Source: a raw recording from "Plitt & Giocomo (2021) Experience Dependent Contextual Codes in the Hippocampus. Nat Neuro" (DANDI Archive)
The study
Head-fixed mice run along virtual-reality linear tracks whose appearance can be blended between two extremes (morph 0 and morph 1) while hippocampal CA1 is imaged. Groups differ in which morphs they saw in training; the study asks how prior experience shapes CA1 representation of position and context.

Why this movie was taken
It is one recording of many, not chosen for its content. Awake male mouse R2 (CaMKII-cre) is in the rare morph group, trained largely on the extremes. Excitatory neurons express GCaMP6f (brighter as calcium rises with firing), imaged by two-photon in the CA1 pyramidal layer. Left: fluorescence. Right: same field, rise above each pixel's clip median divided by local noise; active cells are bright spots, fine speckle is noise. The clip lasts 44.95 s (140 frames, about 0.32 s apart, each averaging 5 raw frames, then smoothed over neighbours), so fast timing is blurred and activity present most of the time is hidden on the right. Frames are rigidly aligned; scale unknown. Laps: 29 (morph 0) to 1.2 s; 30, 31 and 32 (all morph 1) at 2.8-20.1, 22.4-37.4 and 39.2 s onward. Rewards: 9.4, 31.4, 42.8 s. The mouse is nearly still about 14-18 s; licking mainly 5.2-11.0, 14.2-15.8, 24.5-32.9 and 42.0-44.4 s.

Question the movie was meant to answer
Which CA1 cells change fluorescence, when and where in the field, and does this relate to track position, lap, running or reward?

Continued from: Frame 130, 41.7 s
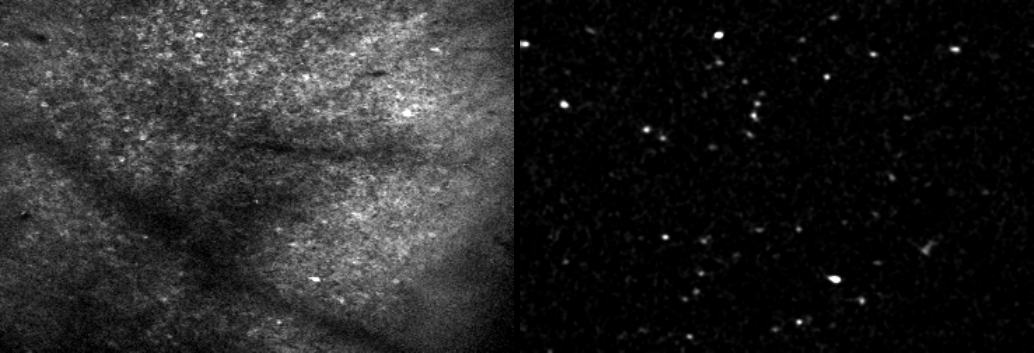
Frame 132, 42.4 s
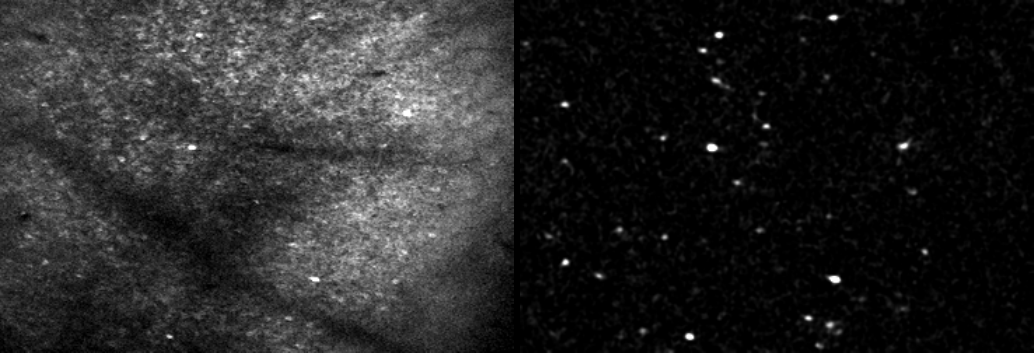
CA1 reaches its broadest co-activity yet just before reward, with roughly forty clear transients at 42.0 s, as the mouse brakes near 200 cm and starts its main licking. A cell between the diagonal and central vessels goes from barely detectable at 41.7 s to strong at 42.0 s and brighter still by 42.4 s, probably from continued spiking. A cell beyond the diagonal vessel and one at the upper edge follow similar courses, so licking, braking or anticipation is a real alternative to position for all three. Reward is still 0.4 s away and cannot be their trigger.

Not every cell follows that onset. The strong lower-patch cell stays on throughout, while the cells at both outer edges of the upper region shut off by staggered steps. Two neighbours nearer the diagonal vessel trade dominance by 42.0 s. The cell between the vessels is neither the one active around reward in lap 30 nor the one active before reward in lap 31; all three lie several cell widths apart. Approach to reward therefore recruits different cells on each lap here, as expected if place dominates, since the three rewards came at 326, 360 and 230 cm.

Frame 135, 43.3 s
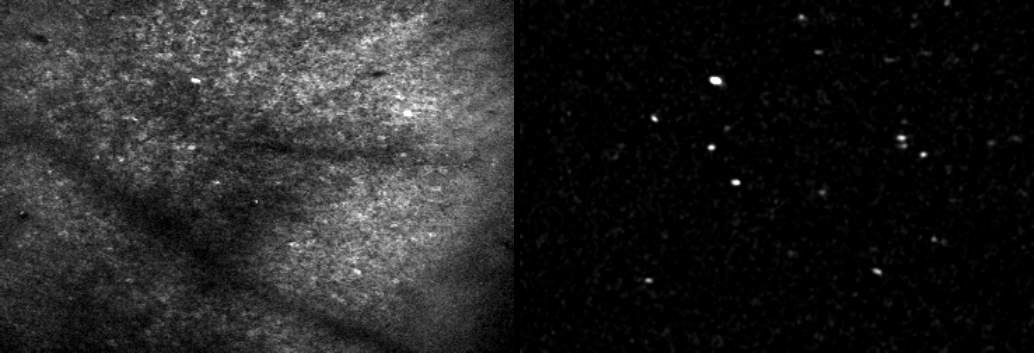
CA1 thins out across reward at 42.8 s rather than being broadly recruited: about a dozen and a half strongly active cells shrink to fewer than ten by 43.3 s. The mouse has come to rest near 230 cm, and CA1 also fell quiet in the unrewarded stop of lap 30, so stopping may account for the drop. The strong lower-patch cell and one beyond the diagonal vessel are weaker after 42.7 s and nearly lost by 43.0 s, consistent with spiking having ended and calcium being cleared.

The strongest survivors were already rising beforehand. An upper-region cell, modest at 42.4 s, becomes very bright by 42.7 s and stays so. A cell in the shade between the vessels climbs alongside it, while another strong cell nearby weakens only by 43.3 s, so these two overlap before they diverge. Licking continues through these changes, so it cannot alone set them; position, braking or anticipation fits better, though smoothing blurs a 0.1 s lead.

An outer upper-region cell clear only from 43.0 s, and a lower-patch cell from 43.3 s, follow delivery and are candidate reward responses. Fields further along the track cannot explain them, because the mouse has almost stopped; rest at this place could.

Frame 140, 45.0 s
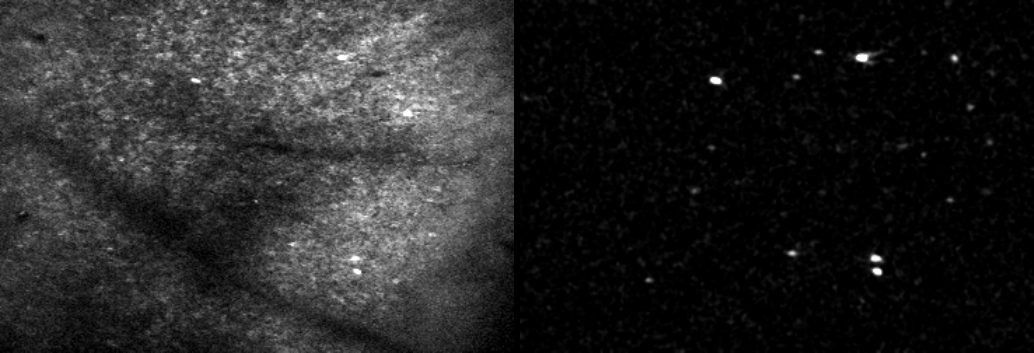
CA1 keeps a small, sustained active set after reward, as the last approach cells shut off and new ones join one by one. The cell in the shade between the vessels weakens from 43.7 s and is lost by 44.3 s. The outer upper-region cell I flagged as a reward candidate is at about half strength at 43.7 s and gone by 44.0-44.3 s, so any reward response there is brief. The lower-patch candidate instead brightens by 43.7 s and stays on.

An upper-patch cell switches on at 44.0 s and is very bright by 44.3 s, probably from a strong spike burst; fine extensions beside it may be calcium in its dendrites. A neighbour of the lower-patch cell follows at 44.6 s, after licking stops, and overlaps with it.

The upper-region cell from before reward also outlasts licking, so licking alone does not hold this set on. The mouse moves only about a centimetre between reward and 44 s, so successive fields do not explain the additions; a signal of this place at rest, or a reward-related state, could. None of the cells strongly active just after this reward was strong just after either earlier one, so no common reward group is evident. Only the last 1.2 s of a morph 0 lap was recorded, so context tuning remains barely tested.

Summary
CA1 pyramidal cells fire sparsely because excitation from CA3 and entorhinal cortex competes with local inhibition; GCaMP6f reports each burst as a transient that outlasts the spiking. Throughout the movie, small, scattered sets of cells replaced one another, most transients lasting about a second. The number of active cells rose and fell with running. It surged as the morph 0 lap ended at 1.3 s, thinned as the mouse slowed toward reward at 9.4 s and was very sparse at 11-12 s while it stood at the reward site. After a short run, about ten cells were briefly bright together at 14.2-14.9 s as it halted; then the sheet was quiet to 17.5 s except for a few cells, one at the central vessel lasting from 13.3 to 18.8 s. Strong transients returned with movement and continued between laps. Lap 31 turned over repeatedly, with a surge at 30.4 s and near silence at 32.3-33.3 s, after reward at 31.4 s. Co-activity peaked at 42.0 s, just before the last reward, then shrank to a small sustained set.

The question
Largely answered for position and running, not for context. Active cells are scattered throughout the sheet. Many return at the same place on the track: of 42 cells strongly active in both laps 30 and 31, 22 peaked within 30 cm of the same position, against about 7 by chance; for laps 31 and 32 it was 17 of 25, against about 9. The clearest are early-track cells shared by laps 31 and 32 and end-of-track cells shared by laps 30 and 31. Position aligned the laps better than distance to reward; time since lap start was not well separated from it for laps 31 and 32. The strong cells near reward or its approach at 9.7, 28.1 and 42.4 s are three different cells. The count of active cells follows running speed (rank correlation 0.76 over two-second means), so the thinning around rewards may reflect stopping. No cell was strong just after more than one reward, and licking cannot explain turnover during continuous licking (24.9-28.1 s). The end of the morph 0 lap shared no more cells with the ends of the morph 1 laps than chance, as remapping predicts, but this is 1.2 s of one lap.

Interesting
Some cells fire at rest. The central-vessel cell and one in the lower patch came on as the mouse neared its stop at 410 cm, yet were silent when it ran through that place in lap 31. They may need place and stopping together; CA1 can signal location during immobility [PMC13400744]. A third cell switched on at 16.5 s with the mouse already still. I am confident of the firing, not its cause. Compare stops at different places, with local field recording.

The first seconds of lap 30 shared few cells with those of laps 31 and 32, although all three are morph 1 and the later two match each other well. Lap 30 followed a morph 0 lap, so the map may take time to switch, or this may be variation between laps. Confidence is low, from one transition. Compare first and later laps after many switches.

Cells fire between laps with no track position. Most differ between the two later gaps, but a minority return (six, against two or three by chance). They could track running or the transition. Align many gaps to lap end and running onset.

Close neighbours sometimes share timing and sometimes hand over. Across the field, cells more than about two cell widths apart were no more alike than distant ones, so these cases are probably chance or signal bleed-through, in line with CA1 lacking topography [PMC12933062].

